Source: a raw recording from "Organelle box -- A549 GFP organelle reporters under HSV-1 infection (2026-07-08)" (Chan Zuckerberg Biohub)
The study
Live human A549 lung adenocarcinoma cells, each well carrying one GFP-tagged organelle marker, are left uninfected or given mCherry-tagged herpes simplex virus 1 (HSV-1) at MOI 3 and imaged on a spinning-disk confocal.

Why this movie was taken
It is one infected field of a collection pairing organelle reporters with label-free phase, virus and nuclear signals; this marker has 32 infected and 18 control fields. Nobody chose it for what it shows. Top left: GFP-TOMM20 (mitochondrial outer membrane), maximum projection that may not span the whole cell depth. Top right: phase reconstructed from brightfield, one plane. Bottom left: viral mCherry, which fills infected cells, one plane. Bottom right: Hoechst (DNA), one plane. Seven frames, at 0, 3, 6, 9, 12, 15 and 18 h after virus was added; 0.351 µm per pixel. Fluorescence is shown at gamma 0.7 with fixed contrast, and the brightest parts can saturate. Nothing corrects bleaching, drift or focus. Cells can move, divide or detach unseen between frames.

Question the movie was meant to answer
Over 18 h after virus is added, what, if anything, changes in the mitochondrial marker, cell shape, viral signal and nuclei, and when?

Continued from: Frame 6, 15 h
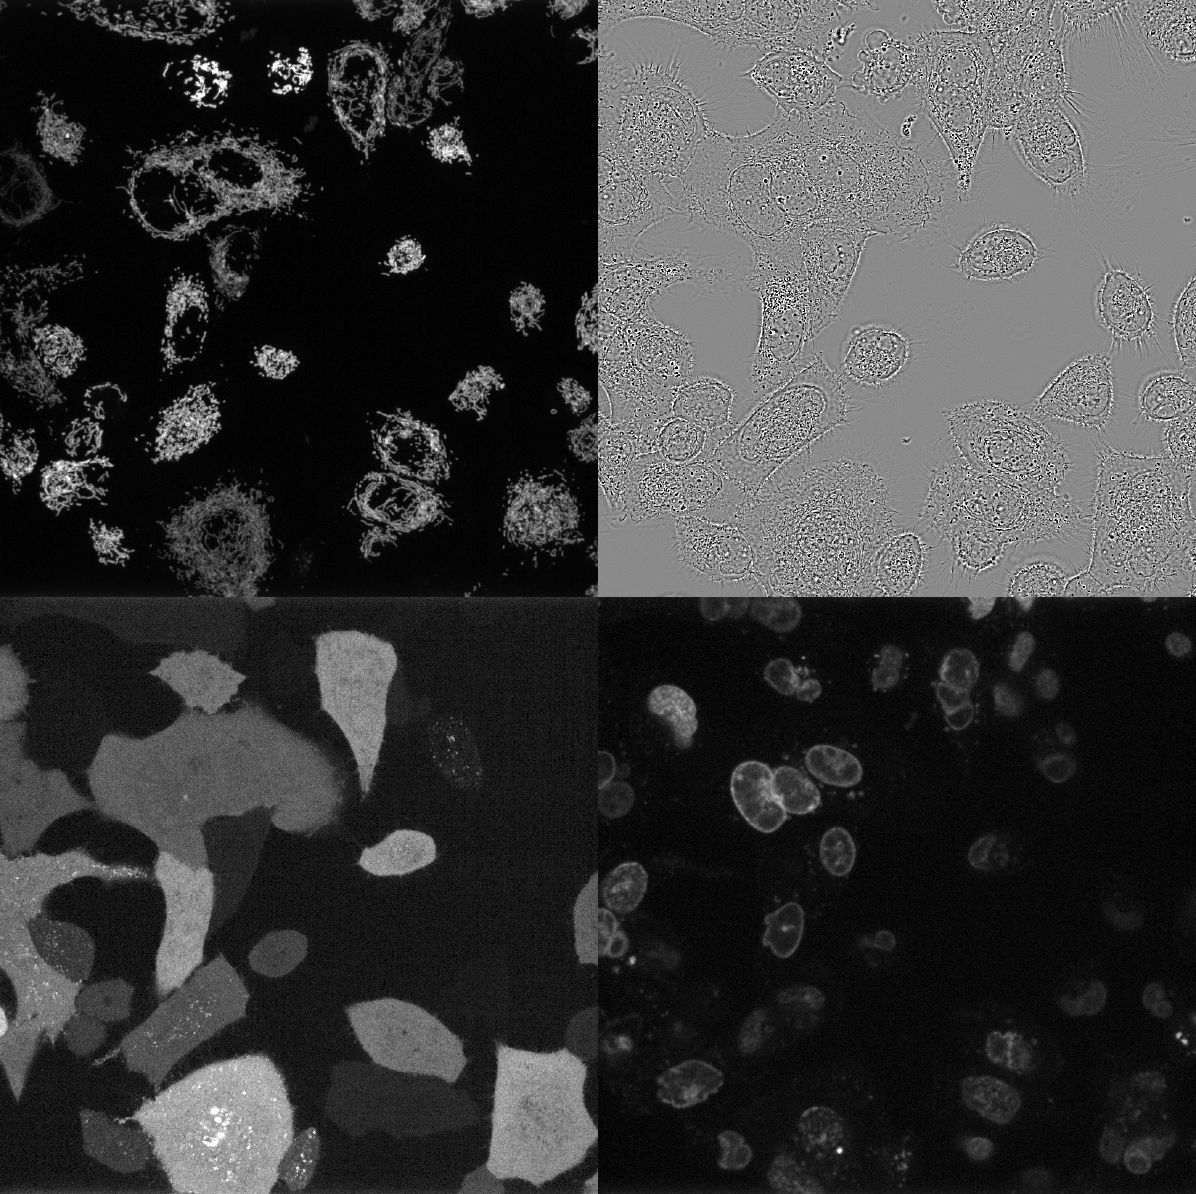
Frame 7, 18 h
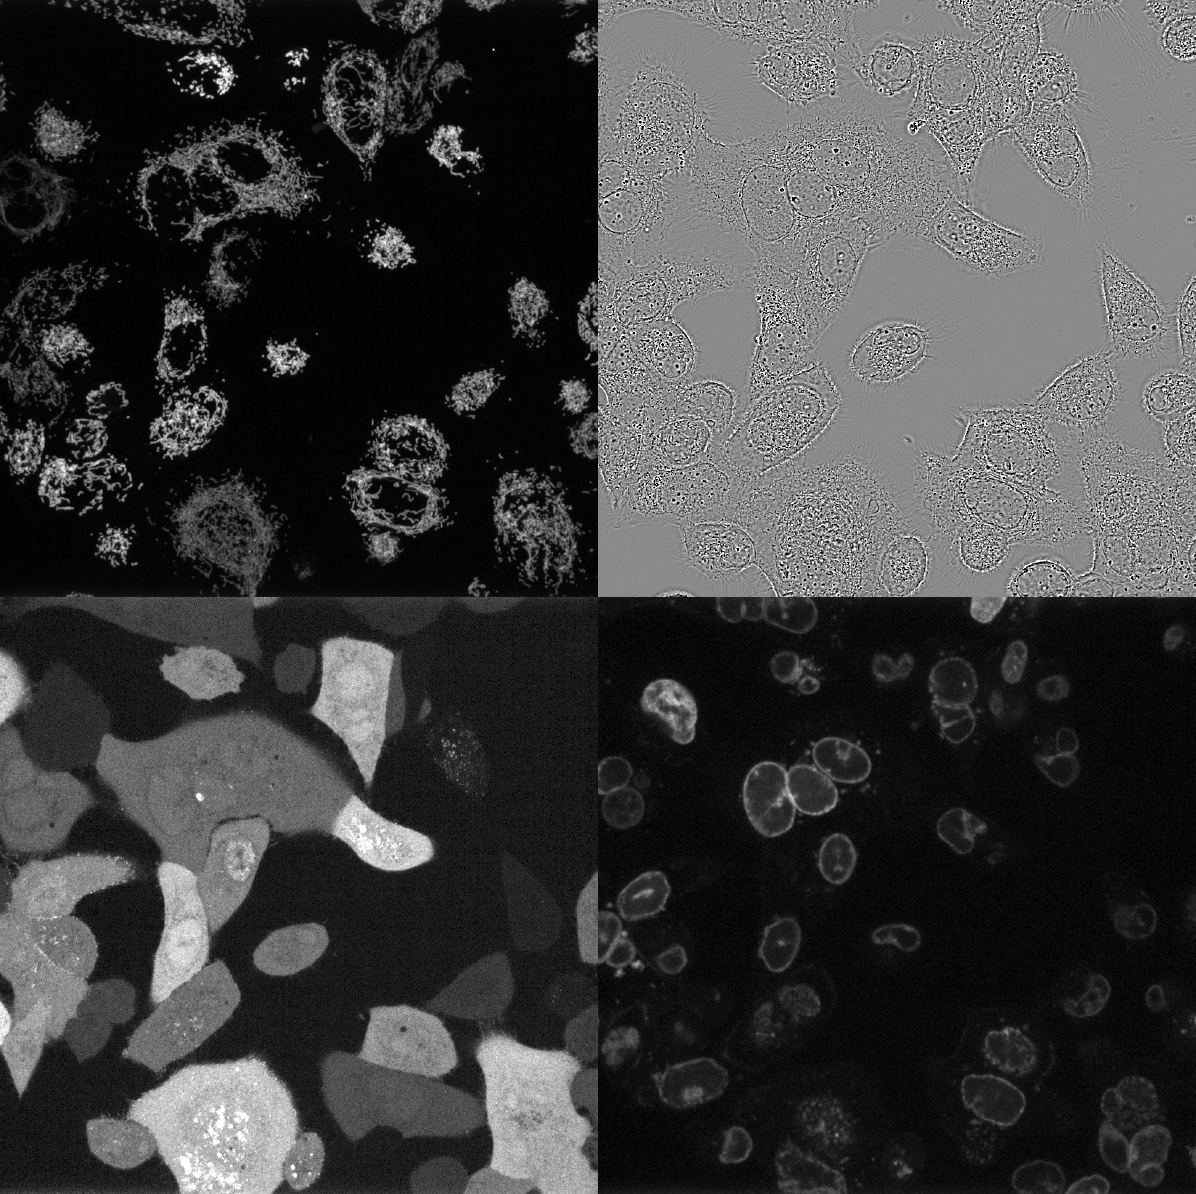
By 18 h infection has reached nearly every cell in view. Late cells, including the triangular ones at the gap's edge and the formerly blebbing cell, are now weakly mCherry-positive. That last cell has rounded again and its mitochondria have contracted into a few clumps, so its partial recovery did not last. The flat cell beside the two daughters stays at mCherry background despite its long-rimmed nucleus, so reporter alone would miss it.

In cells further along, mCherry is concentrating modestly in nuclei: the pear-shaped cell and the bright cell below the three-nucleus patch have nuclei up to about 20% brighter than their cytoplasm, and the cell newly positive beside the patch at 15 h has a granular nuclear ring. This probably reflects viral protein at replication or assembly sites. More nuclei have Hoechst-stained rims and pale interiors, consistent with expanding replication compartments, though sharper focus may contribute; uninfected nuclei at 18 h stay textured throughout.

The gap cell has extended to touch the patch, yet a sharp mCherry boundary remains, so contact alone does not cause fusion.

Mitochondria stay mixed: short pieces in many cells, filaments in the pear-shaped one. Pieces per mitochondrial area are now above every control field. Most cells remain attached, so viral expression and nuclear remodelling have outpaced any widespread cell loss.

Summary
HSV-1 uses the host nucleus to transcribe and copy its genome and the cytoplasm to make protein. At 0–3 h, A549 cells migrated, rearranged their mitochondria and entered mitosis without detectable mCherry. Viral expression appeared in two cells at 6 h, about nine outlines at 9 h, fifteen at 12 h and nearly thirty at 15 h, then nearly all by 18 h.

From 9 h, chromatin in many infected nuclei formed a rim around a paler interior, probably pushed outward by unlabelled replication compartments. A late-expressing cell still had bright, textured chromatin at 18 h, which fits remodelling following infection stage. Bright mCherry bodies lay at or over the large, dim cell's nucleus from 9 h and increased later; by 18 h several nuclei were modestly mCherry-enriched.

Cells narrowed or rounded around the gap from 6 h, and some neighbours probably fused by 12 h. Mitochondria lengthened at 6–9 h, then broke into shorter pieces at 12–18 h. Most cells stayed attached, but nuclei in view stayed near 40 while two control fields rose from 32–38 to about 60, so population growth stopped.

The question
The movie answers much of it, helped by three uninfected and two other infected fields. Viral expression is clearest: first visible at 6 h, widespread at 9 h and nearly universal at 18 h. Nuclear rims appear from 9 h, with more at 15–18 h, and are absent from control nuclei at 18 h; fading Hoechst signal, which also occurs in controls but less, and focus limit intensity comparisons.

Cell shape changes from 6 h, before many of those cells express mCherry. Bare area grew from about 9% to 20% of this field by 18 h, while control gaps shrank from 22–26% to 2% or less, so retraction is probably an infection effect. Mitochondrial pieces per area fell by about a third by 9 h and then more than doubled. Both other infected fields share this fall and rise; controls do not. Other work also reports elongated mitochondria during HSV-1 infection [PMC9262197]. Perinuclear clusters exist at 0 h and in controls, mitosis also fragments mitochondria, and some positive cells keep filaments, so no single cell's shape or network proves infection. These fields come from two wells per condition, and 3 h sampling leaves timing coarse.

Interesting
1. Nuclear remodelling and reporter brightness are uncoupled: a flat cell had rimmed chromatin from 9 h yet stayed at mCherry background through 18 h, and at 15 h a weakly positive cell beside the three-nucleus patch was already rimmed. The reporter may lag replication, fail in some infected cells, or vary with protein output. I am fairly sure of the mismatch, not its cause. Test: label ICP8 and viral DNA alongside mCherry, with and without a viral polymerase inhibitor.

2. Fusion seems selective. One evenly bright mCherry patch covered three nuclei by 9 h and their mitochondria joined by 12 h, but it kept sharp mCherry boundaries with touching neighbours through 18 h. Viral glycoprotein levels or receptor availability may decide which contacts fuse. Fusion is likely, selectivity tentative. Test: mix cells carrying different cytoplasmic dyes and block gB or gD.

3. One cell stayed round from 3 to 9 h, turned mCherry-positive at 6 h and appeared as two equally positive daughters at 12 h. Infection may prolong mitosis rather than block it, or the cell may have been slow anyway. I am moderately sure it divided, though its DNA was never clearly in plane. Test: image H2B and tubulin every few minutes, infected and uninfected.

